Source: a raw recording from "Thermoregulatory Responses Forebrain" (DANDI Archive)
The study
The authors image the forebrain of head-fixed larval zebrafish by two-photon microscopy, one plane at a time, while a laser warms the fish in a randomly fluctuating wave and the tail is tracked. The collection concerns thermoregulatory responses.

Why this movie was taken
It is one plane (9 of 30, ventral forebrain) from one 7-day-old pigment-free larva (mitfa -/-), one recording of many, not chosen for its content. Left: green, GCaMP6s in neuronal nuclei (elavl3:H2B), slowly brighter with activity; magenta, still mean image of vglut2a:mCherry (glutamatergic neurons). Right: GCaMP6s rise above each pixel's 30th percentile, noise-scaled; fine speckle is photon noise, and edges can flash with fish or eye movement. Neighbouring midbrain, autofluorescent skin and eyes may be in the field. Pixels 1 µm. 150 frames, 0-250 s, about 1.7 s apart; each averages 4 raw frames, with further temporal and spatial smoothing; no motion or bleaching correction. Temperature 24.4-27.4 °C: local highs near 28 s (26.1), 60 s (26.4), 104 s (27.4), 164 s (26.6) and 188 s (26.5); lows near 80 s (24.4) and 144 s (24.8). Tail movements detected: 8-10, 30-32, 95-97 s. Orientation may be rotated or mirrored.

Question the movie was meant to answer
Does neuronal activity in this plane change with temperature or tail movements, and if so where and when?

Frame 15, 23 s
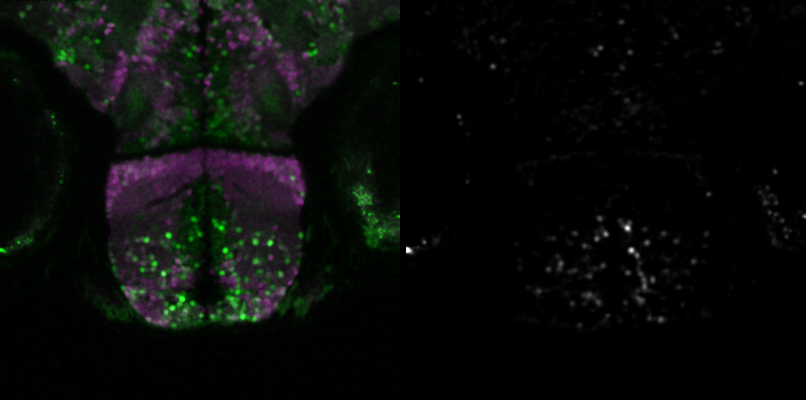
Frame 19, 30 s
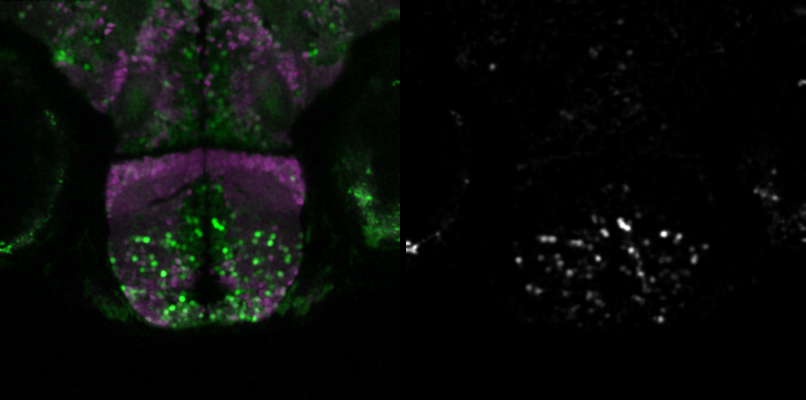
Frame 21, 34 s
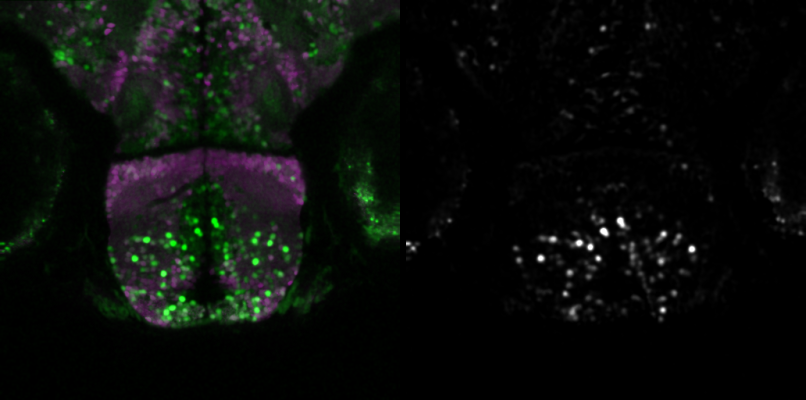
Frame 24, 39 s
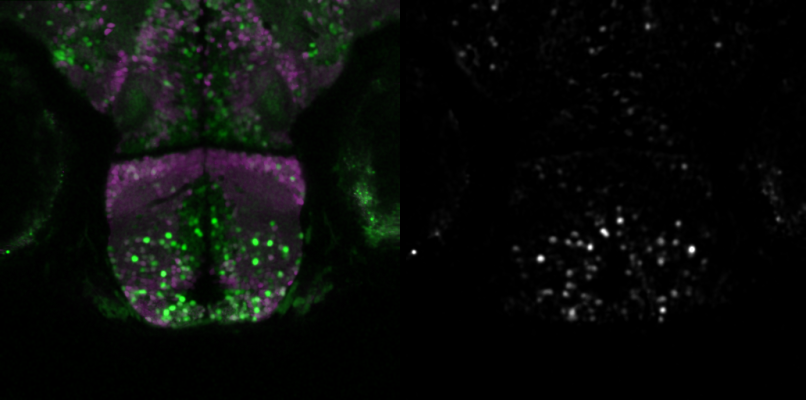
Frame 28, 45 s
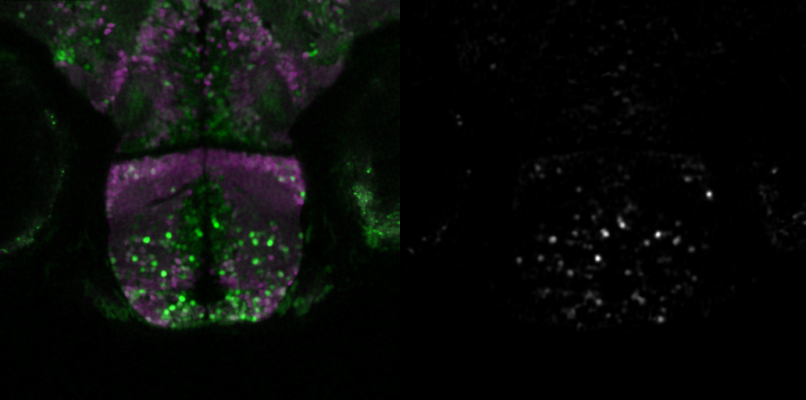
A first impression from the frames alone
The warm-phase cells may encode the size of a warming step relative to the recent past, not absolute temperature. The midline signal returns at the 248 s high (only 25.8 °C) after a rise of about 0.6 °C from 25.2 °C, yet misses the warmer 124 s high (26.2 °C), which followed a rise of only 0.3 °C from 25.9 °C. It also misses 208 s (25.8 °C, about 0.4 °C above the 200 s low). It is strong after the large rises to 104 and 164 s and weaker at 60 s after a step of about 0.5 °C. That ordering suggests relative coding with adaptation, beyond the simple correlation in the summary. A decline of response with time or a plane shift could distort the comparison.

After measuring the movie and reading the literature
One midline forebrain nucleus tracks recent warming
In one young zebrafish, one bright nerve-cell nucleus near the midline of the forebrain lit up when the fish became warmer than it had been seconds earlier rather than when it was simply warm, a kind of response that the laboratory that made the recordings has already described.

The first reader noticed that a streak near the midline of the ventral forebrain returns at a cool 248 s high but is nearly absent at the warmer 124 s high. The ordering is there. Across eleven highs the streak and its brightest nucleus follow the preceding temperature step (rank correlation 0.91-0.94) and the steepest slope (0.91-0.98) more than absolute temperature (0.45-0.56), also without the movement-linked highs. The tissue moved by less than a pixel and the plane was not visibly lost at the weak highs.

The generalisation to "warm-phase cells" fails. When 23 midline nuclei are measured singly, 2 are clearly brighter at 248 s than at 124 s, and one is clearly the reverse. Six of 23 are predictable from temperature on held-out data: three by warming rate, two by warming relative to a recent mean, one equally by both, none by absolute temperature. In the streak as a whole the recent-mean model does poorly (0.13 of variance), while rate explains 0.63. The streak's peak ordering comes mainly from one nucleus.

That nucleus is the remaining case. With settings chosen only on training stretches, temperature minus a leaky 10-20 s mean explains 0.79 of its held-out variance, rate 0.63 and absolute temperature 0.29; none of 18 time-shifted temperature traces gives a positive score. Simulated cells with noise and display clipping are assigned to the right model in 60 of 60 runs. Its free kernel is positive over 0-8 s and negative over about 10-22 s. Against this, 26 frames are saturated, the surround of the nucleus gives a tie, an earlier coarser fit slightly favoured rate, and the model underpredicts 248 s. That the nucleus follows recent warming is shown; that it needs a memory beyond rate is likely but unsettled. Equal steps from different baselines would test it and are not in these data. Where any adaptation arises is untested.

The wider type, rate or relative warming over absolute temperature, accounts for 78 of 82 predictable forebrain nuclei, among 453 measured in four ventral movies, with rate and recent-mean models about equal (40 and 38); one of the four movies is inconclusive.

The source is the MINE study (PMC10310322), which deposited these data. It reports forebrain-enriched clusters that respond to slow heating or cooling and says its 10 s history may be too short, perhaps because of the slow indicator. What could be new is a longer reference in one nucleus of one fish.

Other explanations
1) Smoothed, thresholded warming rate. For: wins in the ROI (0.63 against 0.13), and for 3 of 6 predictable midline nuclei, and for 12 of 19 predictable nuclei in this movie; slope ranks the ROI peaks as well as step (0.98 against 0.94). Against: loses in the brightest nucleus (0.63 against 0.79). About 40% for that nucleus; the more likely account for the ROI.
2) Absolute temperature with fixed lag and threshold. Nested R² 0.29 in the brightest nucleus and 0.23 in the ROI; 0 of 6 predictable midline nuclei. A time trend adds little (0.45 at most). For: two left-midline nuclei correlate better with temperature, (222,195) 0.56 and (250,197) 0.55-0.70, but neither is predictable on held-out data. About 4%.
3) Tail movement. Movement only at 8-10, 30-32 and 95-97 s; result holds without these periods. About 2% as main cause; it may add to the 10, 28 and 104 s peaks.
4) Focus or plane change. Small drift, high frame correlation, skin and diencephalon components weakly tied to temperature (|r| at most 0.34). About 3%; loss of single nuclei in z cannot be excluded.
5) Bleaching or fatigue. Does not give 248 s larger than 124 and 208 s.

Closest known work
PMC10310322 (opened; source paper): same fish line, stimulus and dataset; reports forebrain-enriched slow warming (cluster 1) and cooling (cluster 4) receptive fields with zero crossings, that is, change rather than absolute temperature. Differs: brain-wide clusters, 10 s window, no single-peak comparison. Left as new: at most a 10-20 s reference in one nucleus of one fish.
Haesemeyer et al. 2018 and 2019: cited in that paper for neurons computing rate of temperature change and neurons integrating temperature; not opened (one guessed id was not in the collection).
PMC9946826 (abstract opening seen, not opened): warm and cool neurons of mouse cortex with different temporal responses; other species and region.

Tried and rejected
- Population claim for the streak: rejected; whole-ROI leaky-reference nested R² 0.13 with ten folds and -0.23 with six, although 0.82 after 115 s, so it does not generalise across the clip.
- Graded recruitment of neighbours by step size: dropped; only 6 of 23 midline nuclei are predictable.
- Non-nested scores of a check (0.84, 0.74, 0.38 in the brightest nucleus): optimistic, replaced by a check.
- Training on the 104 and 164 s warmings ranks the other highs (r = 0.94) but underpredicts 248 s (0.44 predicted, 0.85 measured) and 188 s (0.56, 0.85).
- Leaky-reference fraction of nuclei is not above the shift null in rec_15976485 (p = 0.06-0.08).
- Maps show rate, temperature and cooling nuclei intermixed.
- Skin and eye components as focus proxy: no explanation.
- Could processing produce it? Four-frame averaging, 1-2-1 smoothing and 1.1 px blur slow and blend signals but cannot favour 248 s over 124 s. Clipping and smoothing at frame level were simulated: no false leaky winner in 40 rate or absolute runs. Spatial blur can blend neighbours, and the clip omits earlier temperature and the end of the 248 s response.

